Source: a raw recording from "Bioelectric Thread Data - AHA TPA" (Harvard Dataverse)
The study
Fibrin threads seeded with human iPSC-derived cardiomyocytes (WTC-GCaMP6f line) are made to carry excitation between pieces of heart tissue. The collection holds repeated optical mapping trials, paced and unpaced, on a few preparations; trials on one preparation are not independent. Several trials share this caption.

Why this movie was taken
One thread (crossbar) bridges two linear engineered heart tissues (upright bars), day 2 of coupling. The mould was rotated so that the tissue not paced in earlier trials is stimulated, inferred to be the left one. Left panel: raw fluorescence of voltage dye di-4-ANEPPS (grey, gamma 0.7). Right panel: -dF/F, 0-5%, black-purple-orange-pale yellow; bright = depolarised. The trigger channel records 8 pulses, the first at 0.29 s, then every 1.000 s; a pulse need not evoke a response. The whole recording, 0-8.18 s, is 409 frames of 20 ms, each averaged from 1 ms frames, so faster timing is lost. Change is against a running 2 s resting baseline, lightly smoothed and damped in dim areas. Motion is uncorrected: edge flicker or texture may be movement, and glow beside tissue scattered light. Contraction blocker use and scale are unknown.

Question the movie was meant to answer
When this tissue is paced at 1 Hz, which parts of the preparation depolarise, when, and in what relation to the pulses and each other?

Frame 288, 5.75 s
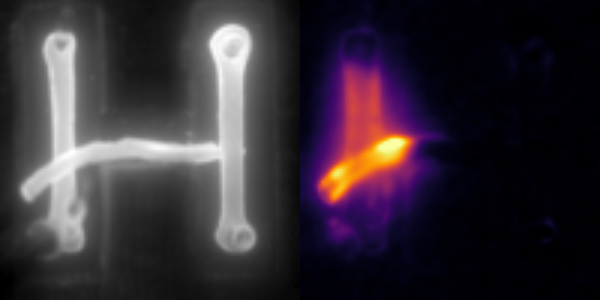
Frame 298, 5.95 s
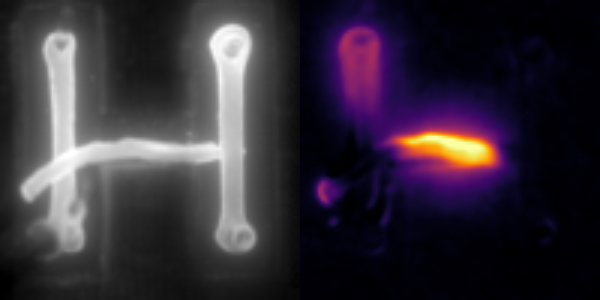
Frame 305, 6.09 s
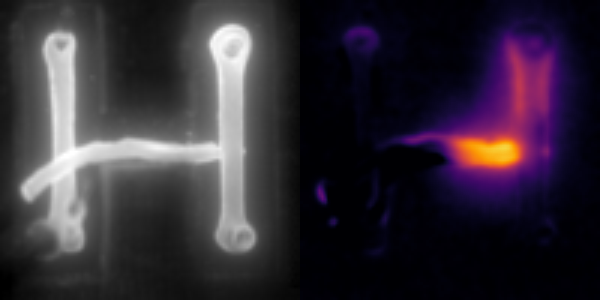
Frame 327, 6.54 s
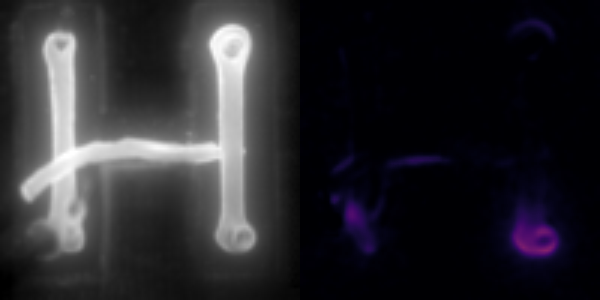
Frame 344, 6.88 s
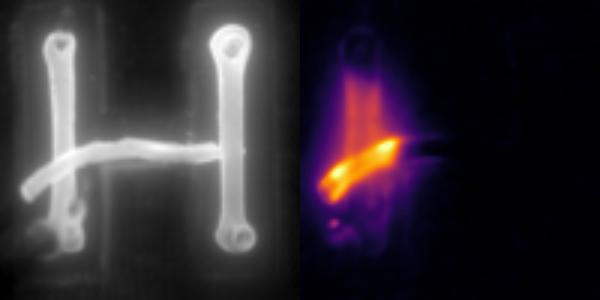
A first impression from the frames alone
The right tissue fires from its own upper third while the thread's wave is arriving, giving a probable fusion beat. Frames: by about 5.99 s the upper third of the right tissue is depolarised while the thread's wave is still short of the contact and the muscle between is at rest. By 6.07-6.09 s the upper part is clearly active with the lower half quiet, and the upper shaft later recovers first. All other right-tissue beats start at the junction. The lower half fires about 0.15 s after the thread's wave reached the contact, as in purely thread-driven beats. Inference: a spontaneous focus collided or fused with thread drive. The last pulse was 0.7 s earlier. The focus fired about 1.55 s after its last activation, yet stayed silent over about 1.8 s before the second beat, so it is irregular. A stretch trigger from the contracting left tissue and thread is a speculative alternative.

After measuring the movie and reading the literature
A natural pacemaker and the thread share one beat
In one beat of 33, a strip of lab-grown heart muscle was excited from two places almost at once, a spot near its top that also starts beats without stimulation and the living thread joined at its middle, and the two waves appear to meet just above the join.

What could not be tested comes first. The 1 ms frames are not here, the thread was not cut and no drug was given, so the cellular cause of the extra beat is untested and the meeting of the waves is inferred from 20 ms frames.

Two strips of human heart muscle are joined by a cell-seeded thread. In 32 of 33 right-strip beats across five movies, the upper part of the right strip is excited after the thread's contact, with the wave running up from it. One beat differs. At 5.96-6.00 s a patch in the upper third depolarises in the raw fluorescence while the muscle below it is at rest and the thread's wave is still arriving. At y 26 it is half-activated 61 ms after the thread's last stretch, against 306-336 ms in this movie's four other measurable beats. Dimming is normal in size, and the upper end moved by less than 0.01 px at onset.

The site is not a one-off. In the unpaced trial 035, which overlays this preparation when turned by 180 degrees (correlation 0.95), 5 of 7 beats begin at the same level of the same strip. In 3 of those 5 the thread and other strip are at rest, so the site can fire by itself; in 2 of 5 the other strip is active, as it is here. A mechanical influence on timing is therefore unlikely but not excluded.

Was it fusion? After subtracting the thread's glow, activation on the right edge is latest at y 44-47 (142-144 ms) and earlier both above (129 ms at y 41) and at the contact (131 ms at y 50), as expected if two fronts meet just above the contact. The lower half follows the matched thread-driven beat to about 2 ms, and the focus acting alone in 035 needs at least 261 ms to reach y 56, against 87-109 ms here. Against this, the focal front runs faster than in 035 and by extrapolation would have reached y 56 only about 17 ms later; the match with another movie's post-pause beat is 9 ms off; and there is no local amplitude peak at the meeting line. I put real fusion at about 0.85.

The focus has no simple clock: 5 of 6 upper-site intervals of 1.55 s or more ended without it.

No paper for the dataset was found and the record does not mention this. The nearest opened work, PMC12900431, treats competing pacemakers in iPSC-cardiomyocyte spheroids and patients. What is left as new is one mapped example at a thread junction in one preparation. It cautions that activity in the receiving strip should not be credited to the thread without an activation map.

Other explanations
1. Focus captured the whole strip. Against: y 50 activates before y 44-47, and the lower half matches thread drive; 035 focus-alone delays are far longer. For: near tie described above. About 0.12.
2. Stretch by the contracting left tissue and thread. Against: 32 of 33 beats follow the same left and thread activity without it; 3 of 5 focal beats in 035 start with everything else at rest; upper-end displacement before onset is about 0.002 px at frame 297 and 0.008 px at frame 300, by a method that recovers injected 0.02 px shifts. For: left tissue and thread are depolarised at onset here, and 2 of 5 focal beats in 035 share this. Whether stretch shifted the timing is untested. About 0.07.
3. Delayed capture by the 5.29 s pulse: about 0.69 s late; 0 of 32 other beats show it. Under 0.03.
4. Hidden fast path from the thread: intervening rows quiet at onset, thread not yet at the contact. Under 0.02.
5. Artefact: see raw dimming, displacement and averaging checks. Under 0.02.
6. Within the ectopic explanation, afterdepolarisation versus automaticity cannot be told apart; the paired 0.87-0.93 s beats in 035 keep the former open.

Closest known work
Nearest: PMC12900431 (passages read), interaction of a focus with another rhythm (modulated parasystole) using phase responses of human iPSC-cardiomyocyte spheroids. Same: two competing pacemakers. Different: spheroids, models and patient ECGs in the passages read, no mapped meeting of waves in a strip.
PMC11358004 (passages read): grafts in pigs as focal automatic sources, fusion beats as an ECG criterion; in vivo, no thread.
PMC11263024 (passages read): graft as ectopic pacemaker, HCN4 silencing; no fusion passage returned.
PMC13710728 (passages read): voltage-mapped engineered heart tissue with ectopic beats from early afterdepolarisations; no second input.
PMC4452796 (passages read): rat monolayers with several shifting initiation sites.
PMC8249938 (passages read): optical pacing of iPSC-cardiomyocytes by attached spheroids, incomplete capture; no fusion.
PMC12666964, PMC6321649 (openings only): clinical parasystole with fusion.
Left as new: one mapped example at a cell-seeded thread junction.

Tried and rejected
Regular 1.55 s escape clock: 5 of 6 upper-site intervals of 1.55 s or more ended without a focal beat; intervals in 035 alternate about 0.9 s and 3.1-3.8 s. Uncorrected half-maximum times at y 44-53: replaced by glow-corrected times. Earliest-pixel search in 052: pulled to the thread by glow (y 39 +/- 13); it works in 035. Phase-correlation shift test: returned only zeros, its sensitivity check failed to run, so replaced by a gradient fit that recovers injected shifts of 0.02-0.3 px. Collision mark from a local amplitude peak: not found. My earlier statement that the site in 035 always fires before the thread or after quiet was too wide: true for 3 of 5.
Projection, averaging, excerpting: single-plane camera, whole recording, no duplicate frames. Averaging to 20 ms blurs but cannot create a separate early site; the onset is also in the raw panel, free of the running baseline. It does limit the meeting line, where differences of 2-20 ms rest on interpolation.

